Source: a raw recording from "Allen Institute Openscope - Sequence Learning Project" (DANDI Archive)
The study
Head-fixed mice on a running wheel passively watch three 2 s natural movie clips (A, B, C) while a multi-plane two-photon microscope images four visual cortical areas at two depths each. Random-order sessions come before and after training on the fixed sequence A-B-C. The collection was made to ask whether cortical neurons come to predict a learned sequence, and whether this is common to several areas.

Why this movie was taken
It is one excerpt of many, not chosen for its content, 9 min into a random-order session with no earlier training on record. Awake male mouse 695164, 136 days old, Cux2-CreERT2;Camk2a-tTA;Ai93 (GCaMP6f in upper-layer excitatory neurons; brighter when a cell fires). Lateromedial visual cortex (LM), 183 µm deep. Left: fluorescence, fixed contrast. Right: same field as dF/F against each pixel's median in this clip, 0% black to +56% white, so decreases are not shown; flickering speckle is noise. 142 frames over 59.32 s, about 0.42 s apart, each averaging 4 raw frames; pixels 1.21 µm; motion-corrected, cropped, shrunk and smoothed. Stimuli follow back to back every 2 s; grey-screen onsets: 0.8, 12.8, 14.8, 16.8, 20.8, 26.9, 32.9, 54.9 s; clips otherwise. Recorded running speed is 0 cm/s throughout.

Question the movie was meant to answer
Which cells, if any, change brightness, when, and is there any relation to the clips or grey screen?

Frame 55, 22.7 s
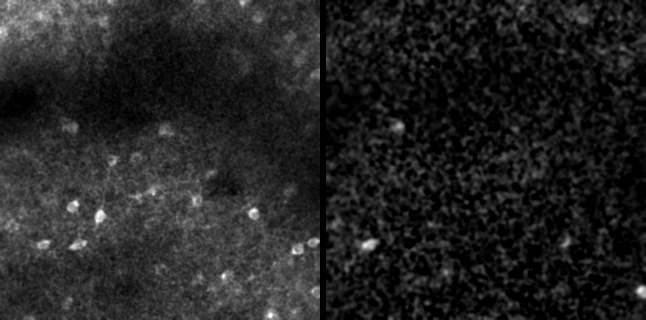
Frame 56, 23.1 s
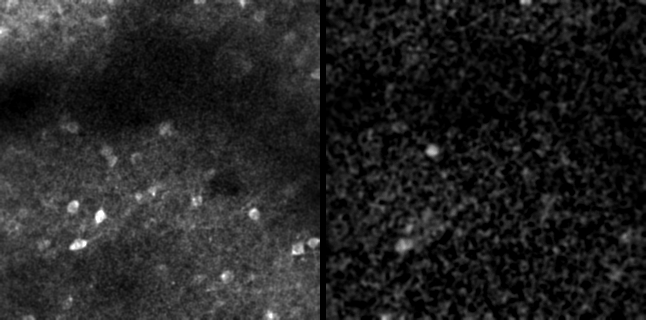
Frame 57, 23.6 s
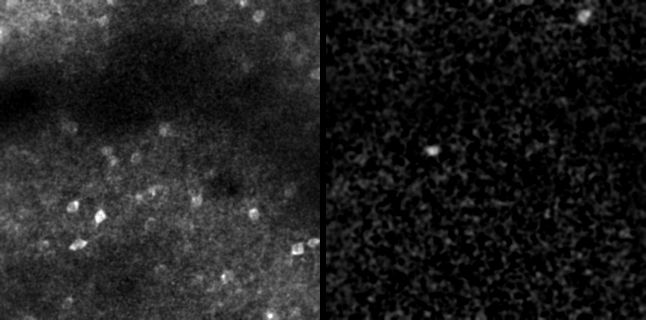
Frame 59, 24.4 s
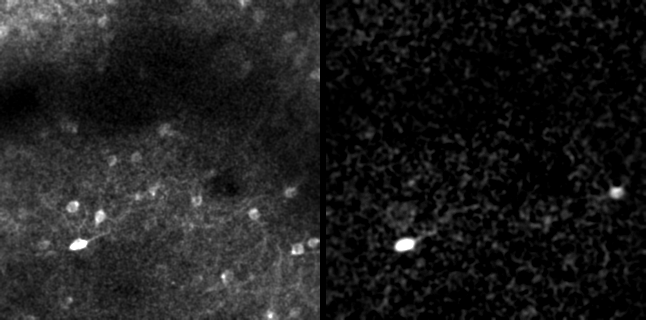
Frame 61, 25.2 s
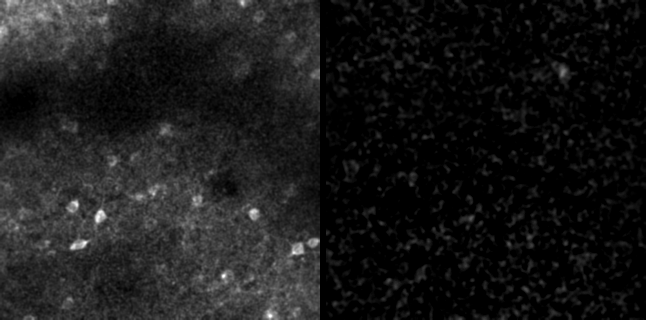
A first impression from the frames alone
Possible clip-A neuron firing about 1.4 s into A, missed by the summary. The sheets show the same patch raised at 20.2 s and 30.3 s, each about 1.4 s into a clip A. The notes also record a soma beyond the shadow at 26.1 and 26.5 s (1.2 and 1.6 s into A) and a close neighbour at 38.3 s (1.4 s into A). If these are one cell, it answered four of six A presentations at one latency and would be the first A-tuned cell of the excerpt. The sheets show nothing there at 40.4 or 50.5 s. The shared identity is inferred, and the rises are moderate.

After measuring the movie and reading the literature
One neuron fires late in film clip A
A single nerve cell in a mouse's visual cortex lit up about 1.2 to 1.6 seconds into one of three short films, clearly in four of six showings and in none of 23 other stimuli, and what is very probably the same cell did so in three of ten showings a week later.

What cannot be tested comes first: there was no full session, partner plane or eye position, so I cannot say what in clip A drives the response, or by which mechanism.

What is seen is one soma-sized patch (U, x=67, y=43) beyond the vessel shadow that rises clearly in four of six A presentations, at 20.2, 26.1-26.5, 38.3 and 50.1-50.5 s (z 6.7-11.5), each 1.2-1.6 s into the clip, and clearly in none of 23 other presentations. These events agree in position within 3 px and share an outline with a lower-left process. Against the claim, the events at 30.3 and 40.0 s are weak (z 3.6, 2.9) and displaced 5-6 px, and one grey frame reaches z 3.0. The first reader's list is therefore partly wrong: 30.3 s is insecure, 50.5 s was the tail of a real response, and the 'neighbour' at 38.3 s is U itself.

A field-wide label shuffle that ignored the reader's choice returns U at corrected p = 0.002, and at 0.019 with both weak events set to zero. Lateral motion stays within 0.2 px and focus proxies do not follow U. Each frame averages four raw frames and the right panel divides by a median, which blurs timing by about 0.4 s and hides decreases. Neither knows the stimulus order, and the effect is measured in the left panel, so processing could not create A-locking. Excerpting limits us to six A.

Seven days later the same LM field was filmed during fixed A-B-C order. Local registration places U within about 1.5 px of an active soma of similar shape. Its three events all fall late in A (1.16-1.48 s); seven of ten A are silent. Among seven sites with at least three events it is the only one confined to late A. Fixed order means this repeats the timing, not the clip test, and the shared identity is inferred.

U is not the only such cell. Another A site, a B site and a C site pass the scan here, the second A site only narrowly in one run. Three of four other random-order movies have clip-locked sites, one borderline; the fourth has none. L, also active in A, fails correction, and a recent-repeat effect is unsupported.

The nearest paper opened, PMC8397750, already shows V1 movie episodes stable in time and variable in gain over weeks. What is left is one example in LM across a change from random to fixed order, from two one-minute excerpts. No paper on this dataset was found.

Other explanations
1. Chance: corrected p 0.002, or 0.019 with weak events zeroed, plus timing repeat in another movie; about 2%.
2. Events from different cells (the stated refutation): the four clear events agree within 3 px (y 41.5-44.4, x 65.3-67.4). About 3% for those; about 40% for the two weak ones.
3. Movement or focus change locked to A: shifts at most 0.2 px, focus proxies uncorrelated, running zero; about 1%. True axial position was not recorded here.
4. Neuropil: ring signal is up 0.003-0.044 at the events and correlates 0.49 with the unsubtracted trace, so it contributes, but U stands out locally after subtraction; about 2% as sole cause.
5. Cell from the paired plane or out of focus: untestable without the partner plane; the crisp outline argues against it; about 5%. It would change depth, not clip selectivity.
6. U and L are one neuron: zero-lag correlation 0.17, L leads by 0.4-0.8 s (0.38-0.42), L fires at 39.55 s almost without U; about 5%.
7. Indirect drive by eye movement, pupil or arousal evoked by A: no eye data, untested; about 8%.
8. Learned prediction: no earlier training is on record and order is random, so not needed.

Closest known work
Nearest: PMC8397750 (Xia 2021; opened by passages). Same - L2/3 excitatory cells, awake mice, repeated natural movie, sparse episodes stable in time but unstable in gain over weeks. Differs - V1, GCaMP6s, ten imaging fields. Left as new: one example in LM, with a 2 s clip shown first in random and then in fixed order.
PMC8397766 (Marks & Goard 2021; opened by passages): movie responses drift over weeks in V1; says longitudinal imaging of higher visual areas is still to be done.
PMC10619982 (Purandare & Mehta 2023; opened by passages): 97% of LGN, V1 and AM-PM neurons movie-selective with movie-fields, intact in immobile mice; long movie.
PMC10849505 (opened by passages): sequence exposure in V1 L2/3; little evidence of order prediction errors.
PMC7018721 (not opened; abstract only): sparse, reliable image responses in V1.

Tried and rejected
Could not be run: full-session average (only excerpts exist here), partner-plane and eye-position checks.
'First A-tuned cell': rejected; the scan also finds an A cell at x=244, y=228, a B cell at the left edge (about 1.75 s into B) and a large C cell. The second A cell is borderline in one run (T 10.6 against 10.1).
Fixed L-then-U sequence within A: suggestive only. L fails field-wide correction (p 0.39), peaks once at A+0.12 s, and is near silent in the later movie (one z 4.3 frame, A+0.88 s).
Weaker response after a recent A (the two weak trials follow another A by 4.0 and 2.0 s): rho 0.70, p 0.19, n 5 for U; -0.30 for the second A cell; -0.85 (p 0.01), the opposite sign, for the B cell. Not supported. The script stopped on an error before the other movies, so it was not tested there.
Grey-locked site in this movie: none passes correction.
In the later session the second A cell and the edge B cell did not show matching responses at the globally shifted positions; their positions were not locally registered, so this is not evidence of loss, but U's repeat must not be generalised to the field.

